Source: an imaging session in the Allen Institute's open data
# Motor cortex gears up for water that is coming anyway

One neuron in this mouse's motor cortex was wired to a water spout. The brighter the cell glowed, the faster the spout slid toward the mouth. The mouse earned water on its first 106 trials in a row, and over those twenty minutes the neuron's response just before the water tripled. It looks like an animal learning to command a single cell.

Yet there was almost nothing to learn. The neuron's idle glow was already enough to move the spout, and its activity would have worked equally well at random times. The session came close to a different experiment, in which a thirsty mouse waits while a reward creeps toward it.

Under those conditions the top of motor cortex did something orderly. It barely reacted to the tone that opened each trial. Two in five cells then rose together as the spout came near, and fell back when the water arrived, while the tongue was at its busiest. A small group did the reverse. The wired neuron was one member of the rising group, and its apparent learning was shared with the rest.

## The circuit and the experiment

Layer 2/3 of motor cortex combines input from sensory cortex, frontal cortex and thalamus. Its excitatory cells connect to each other and to the deeper neurons that send commands out of the cortex, under the control of local inhibitory cells. A brain-computer interface tests how finely this network can be adjusted, because the experimenter decides which cell matters. In published work on this task, mice raised the activity of that "conditioned neuron" within tens of trials, while most surrounding cells changed little (Daie and colleagues, 2026, preprint).

Here a head-fixed female mouse, nearly eight months old, performed 114 trials in 21 minutes, having already done 72 that morning. About two minutes of rest were recorded before and after. Each trial began with the spout, or port, pulling back and a tone sounding. The conditioned neuron then had ten seconds to bring the port in, and the first lick after its arrival released water. The next trial waited for a brief lull in the neuron's signal. The experimenter's note on the session reads "no learning".

A two-photon microscope followed calcium signals, an indirect measure of firing, in 239 cells of primary motor cortex. They lay 112 micrometres deep, near the upper edge of layer 2/3. The mouse carried the gene-editing enzyme Cas9, but the records do not name the injected virus. The calcium indicator, the labelled cell types and whether any gene was edited are therefore unknown.

Responses below are changes from the second before a trial, as a percentage of the cell's baseline brightness. They come from trials 2 to 104, before a late jump in focus. Fine timing comes from trial 26 onward, when waits were long enough to separate the events.

## The conditioned neuron moved the port by idling

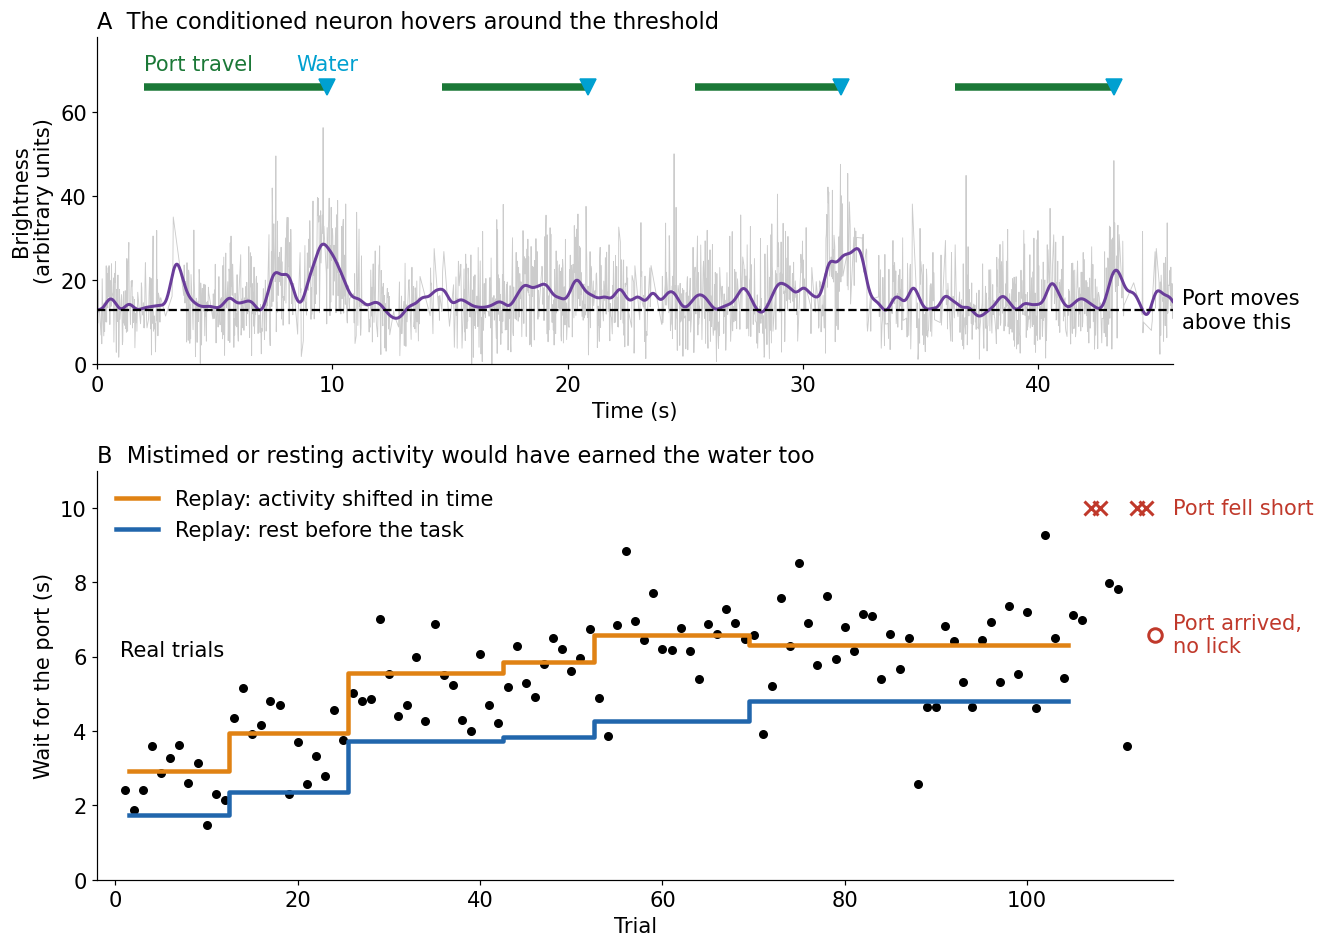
The conditioned neuron's signal was noisy from one frame to the next (grey in panel A), and the threshold for moving the port lay inside that noise. The signal was above threshold 62% of the time while the port travelled, and 57% of the time in the second before a trial began. That idle level accounts for roughly four-fifths of the drive to the port.

The cell did have some control. Trials on which it burst were shorter, and an approximate model of the port, fed with the cell's signal, predicted trial-to-trial differences in waiting time with a correlation of 0.75. But the cell gained almost nothing from its timing. Replayed through that model from random starting points, its activity delivered the port in 5.6 seconds on average, against 5.5 seconds with the true timing, and succeeded on 98% of trials.

The experimenter made the port less sensitive in five steps, about threefold in all. The neuron did not make up the difference, and the median wait stretched from 2.6 to 6.5 seconds. Even at the hardest setting, the cell's resting signal from before the task would have delivered the port in about five seconds, although that signal read 30% brighter, possibly for optical reasons.

The five misses all came in the last eight trials. The focus had been drifting for several minutes, and just before the misses it jumped back to near its starting plane, in a field that had by then faded by about a quarter. The conditioned neuron's baseline ended up 29% lower, and it spent 46% of its time above threshold, down from 66%. That dimming probably explains the four trials on which the port fell short. But the mouse also seemed to be losing interest. It stopped licking ahead of arrival, and on the last trial the port arrived but no lick was recorded.

Reinforcement can single out a neuron only if the outcome depends on what that neuron does. Here a burst brought the water somewhat sooner, and idling brought it anyway. That weak dependence may be why the neuron never caught up with the harder settings.

## Two in five cells climb as the port comes near

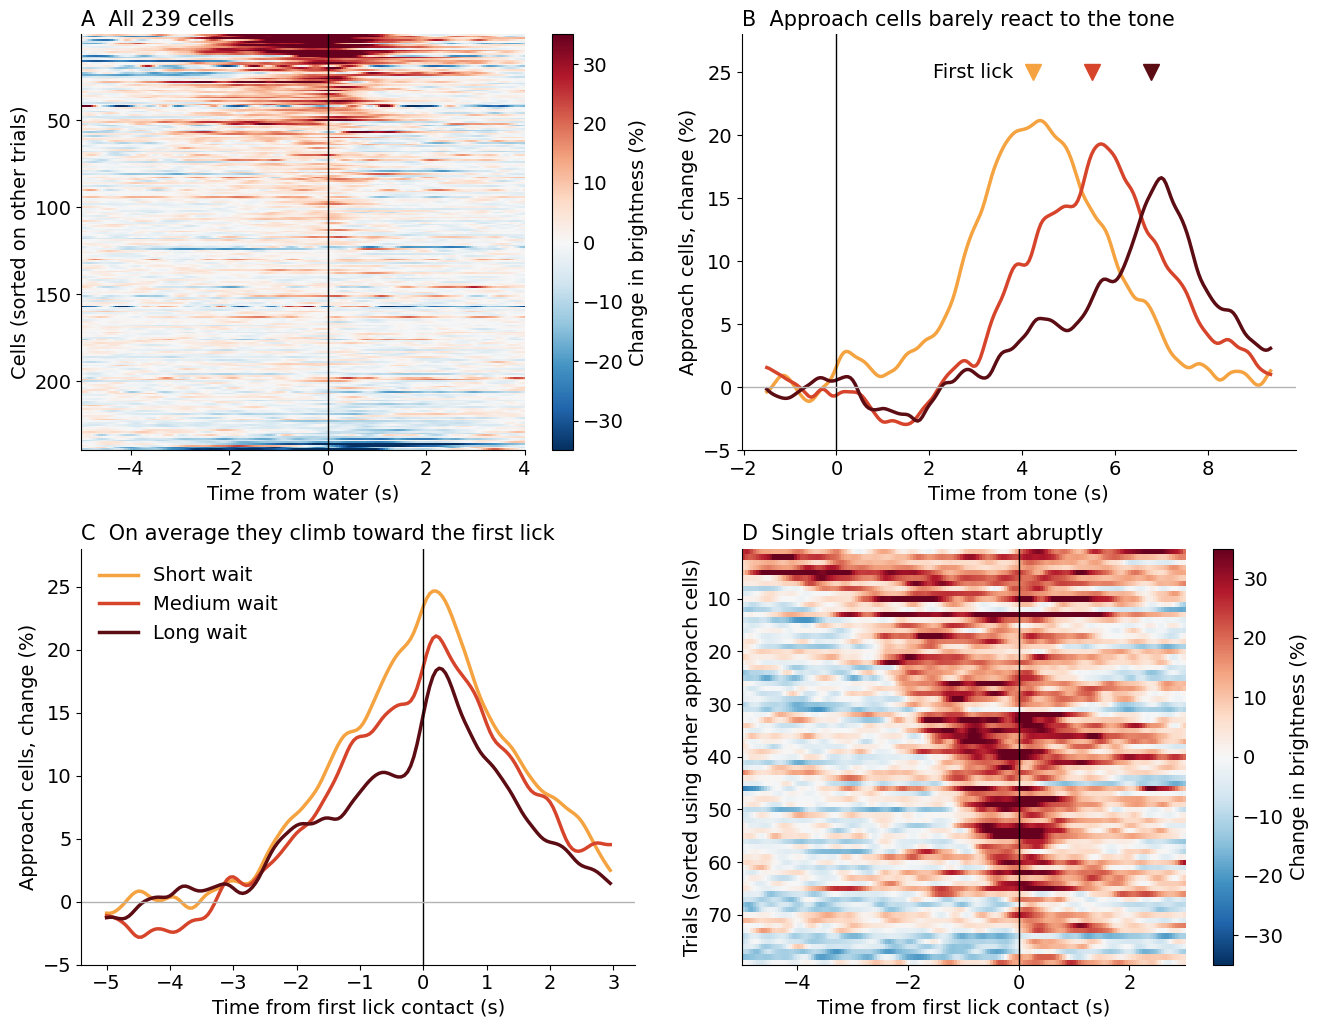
The tone was a poor stimulus for these cells. Only one of the 239 gave a reliable response within 0.7 seconds, and a more lenient test over two seconds found eight that rose and six that fell. This differs from the published account of the task, in which many neurons responded to the start cue. Weak responses could have been lost in this dim recording.

The end of the wait was another matter. In the last second before water, 97 cells (41%) were reliably more active than before the trial. Their median rise was 12%, and the largest was 64%. I will call them approach cells. The conditioned neuron was one of them, with a rise of 36% that ranked eleventh in the field. Cells kept their response sizes, with a correlation of 0.90 between alternate trials.

Averaged over trials, the approach cells began to climb about 2.5 seconds before the first lick touched the port, were halfway up 1.3 seconds before, and peaked 0.2 seconds after contact. On 87% of trials the mouse was licking before the port had finished its journey. The sensor registers only contact, however, so the tongue may have started earlier, while the port was out of reach.

The smooth climb is partly a product of averaging. On single trials the group tended to switch on abruptly (panel D), making most of its rise in about half a second, faster than a noisy but steady ramp would. The switch came at a variable moment, on half the trials between 2.4 and 0.6 seconds before contact.

Activity followed the end of the wait more closely than its start. When the first lick came on average 4.2, 5.5 or 6.8 seconds after the tone, activity peaked at 4.3, 5.7 and 7.0 seconds. Time remaining until arrival predicted 29% of the group's moment-to-moment variation on held-out trials, whereas time since the tone predicted 16%.

Some of this is built into the apparatus. A burst in the conditioned neuron hastens arrival, so arrivals tend to follow bursts in that cell and in any cell that fires with it. In the random replays, however, this effect produced only about a quarter of the group's observed rise. Nor is the rise just spillover from the surrounding mesh of axons and dendrites. That mesh brightened too, but 75 cells still rose with its signal removed in full. Lick-by-lick wobble of the image changed a typical cell by about 1%, and sensitivity to focus was only weakly related to a cell's response (correlation 0.16).

Frontal cortex and striatum are known to ramp before timed licks, with a slope that anticipates when the lick will come (Yang and colleagues, 2025). This mouse had less need of an internal clock, because it could probably feel and hear the port advancing. But a nearby port was not enough. On three of the four trials where it stood waiting over a second, all three late in the session, the group jumped by about 25% when the mouse finally licked, not when the port arrived. My best guess is that the approach cells switch on when the mouse, sensing the port, starts to act, perhaps by whisking, bracing or licking at the air.

## The climb ends with the water, while licking continues

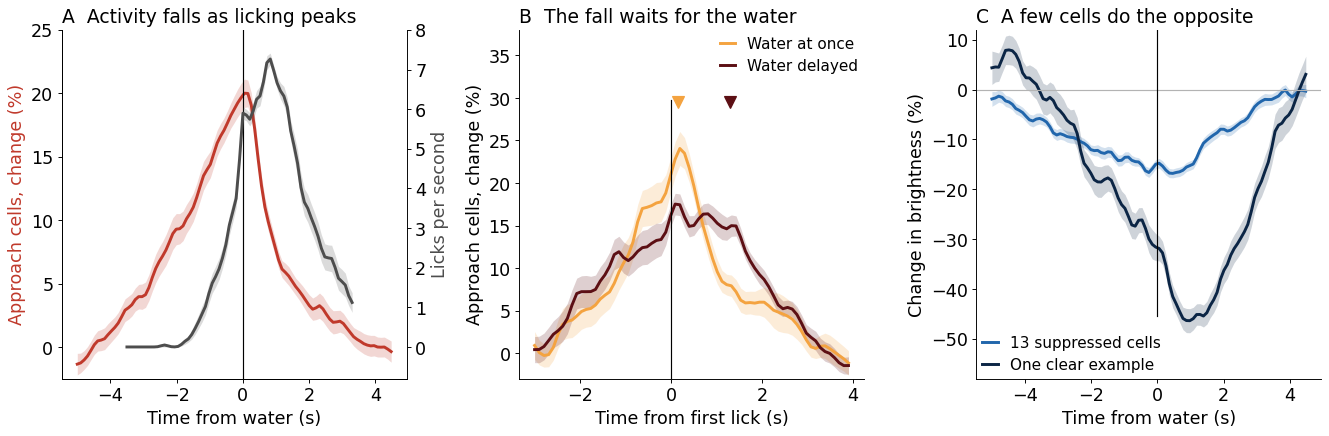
If approach cells simply drove the tongue, they should be most active during drinking. They were not. In the second before water, the mouse made 3.0 licks per second and the group stood 18% above its pre-trial level. Between one and two seconds after water, licking had risen to 5.1 per second and the group had dropped to 5%. Its activity was halfway down 0.8 seconds after the water, about when licking peaked, and licking itself took 1.9 seconds to halve. Because calcium signals outlast spikes, the true drop in firing was probably faster.

Across the field, 117 cells fell between approach and drinking, and only 14 rose. Twenty-three approach cells stayed partly active during drinking, and just nine other cells were raised at that time.

Trials on which the mouse licked too early help to time the fall (panel B, where triangles mark the water). When water followed the first lick almost at once, activity was halfway down 0.8 seconds after that lick. When the mouse had to lick for 1.3 seconds before anything came, the cells held a plateau and took about 2 seconds. Measured from the water, both kinds of trial took a little under a second. Starting to lick again brought the cells partly back. In 36 bouts where the mouse returned to the port after a pause of a second or more, they reliably rose by about 6%, a third of their response on approach.

These cells therefore seem to be tied to starting to lick and obtaining the reward more than to consuming it. One plausible mechanism is that, once water is on the tongue, the brainstem circuits that generate rhythmic licking carry on with little help from this patch of cortex. Another is that reward recruits local inhibition. Inhibitory cells in motor cortex do respond to cues and rewards, in ways that differ by cell type (Lee and colleagues, 2022). The port also stopped moving about a tenth of a second before the water, so the cells could instead be responding to the end of its motion.

## A small group is active between trials and suppressed on approach

Thirteen cells (5%) dimmed in the second before water, by a median of 10% and at most 32% (panel C above). They were halfway down 1.9 seconds before the first lick. They stayed low through the start of drinking and were halfway recovered 1.6 seconds after the water.

Suppression spread during drinking, when 27 cells sat below their pre-trial level. In all, 31 cells (13%) were suppressed in one period or the other. Subtracting a brightening background can create false dips, and only eight cells passed as suppressed on approach without that subtraction. All 27 of the drinking-suppressed cells dimmed in their raw signals as well.

A cell can be suppressed only if it was active beforehand, so these neurons are probably firing in the gaps between rewards. Consistent with that, the thirteen were nearly twice as bright at baseline as other cells, although brightness also makes a dip easier to see. The clearest example swelled and sank smoothly with the trials, with little sign of isolated bursts.

Steadily firing inhibitory neurons would look like this, and their withdrawal could help release the approach cells. There is a precedent in whisker sensory cortex, where parvalbumin-expressing inhibitory cells fire less on trials that end in a lick (Sachidhanandam and colleagues, 2016). Here that is only a guess, and one observation counts against a fixed seesaw. At rest before the task, the two most strongly suppressed cells did move opposite to the approach cells (correlations of −0.36 and −0.53), but the thirteen as a group did not (0.09).

## Few clearly active cells stay out of the task

Seventy-four cells (31%) showed no reliable change around the tone, the approach or drinking. It is tempting to read them as a silent reserve, but most had too little signal to judge. Of the 87 cells whose activity stood out least from the noise, 45 seemed unresponsive. Of the 60 with the clearest activity, only five did, and 40 were approach cells.

So among cells active and bright enough to judge, about nine in ten followed the task. Such broad involvement suggests shared input to the whole patch. It says little about neurons that rarely fire, which this recording would tend to miss.

## The conditioned neuron's response grew along with the group's

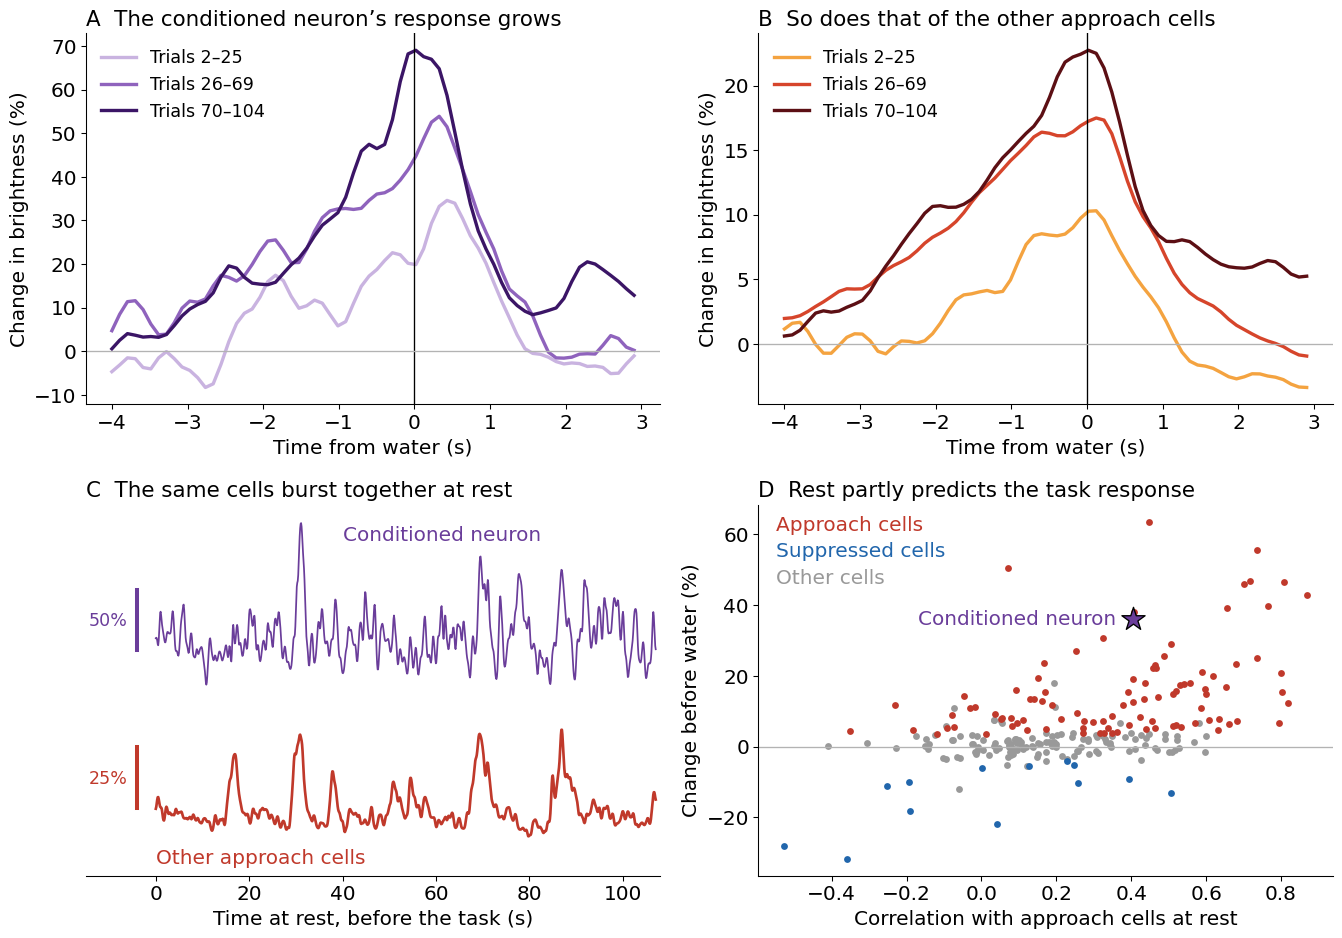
The conditioned neuron's response before water rose from 16% in trials 2 to 25 to 51% in trials 70 to 104. That was the sixth largest increase among the 239 cells. The random replays, which capture the tendency of a less sensitive port to arrive just after a burst, gave a rise only from 9% to 18%. Taken alone, these numbers would pass for selective learning.

But the other approach cells grew too, from 8% to 19%, and 81 of all 97 increased. The suppressed cells deepened from −8% to −16%. From trial to trial the conditioned neuron followed the group, at about three times its amplitude, with a correlation of 0.67. Once that relationship was allowed for, the cell had no detectable upward trend of its own.

The growth also did little for the mouse. Part of it reflects a quieter second before the trial, and measured from its baseline the neuron's activity before water only doubled. Averaged over the whole wait it hardly changed, from 24% to 27% above baseline. Its activity became concentrated at the end of the wait, when the port was nearly there.

What strengthened, then, was the whole pattern of climbing and suppression. Much of the change came in the first few dozen trials, before the focus began to drift and before the water valve's opening was lengthened by half at trial 71. Either could have added to the later growth. Longer waits alone do not explain it, since among trials with waits of about three to five seconds the group's response still rose from 7% in the first 25 trials to 22% afterwards. Licks before arrival rose from 1.7 to 3.0 per trial over the session. The mouse may have been making a stronger general effort that happened to include the conditioned neuron, but this session cannot separate practice from a reaction to the slower port.

## The group existed before the first trial

The approach cells did not need the task to act together. In 107 seconds of rest beforehand they produced seven joint bursts, with peaks of about 20% to 40%, as large as the climb before water or larger (panel C). The more closely a cell followed this shared activity at rest, the more it later rose on approach. The rank correlation was about 0.4, or 0.3 after allowing for differences in signal quality.

The task left this coupling much as it found it. Among cells with usable signals, and with slow drifts set aside, pairs of approach cells had an average resting correlation of 0.23 both before and after. Pairs of cells that neither rose nor fell on approach had 0.10 and 0.11. The rests were too short to say whether the conditioned neuron's tie to the group changed.

The resting bursts may well be moments when the mouse fidgeted or became alert. Movement-related activity is widespread in the mouse brain, and especially strong in motor regions (Wang and colleagues, 2025). If so, the approach cells are a standing group that turns on when the animal stirs into action, bound by common input and perhaps by local connections. The advancing port would prompt that action, and water would end it.

## What this session adds

In this one mouse, superficial motor cortex divided the typical trial into a quiet wait, a broad and often abrupt rise a second or two before the tongue met the port, and a quick release at reward. The cells involved were already coupled at rest. Whether they signal expectation, preparation or unseen movement remains open.

The session also shows that a conditioned neuron can triple its response, and outgrow nearly all its neighbours, with little gain in control of the device. When reward depends only weakly on one cell, that cell's growth can be a magnified copy of what the surrounding circuit is doing.

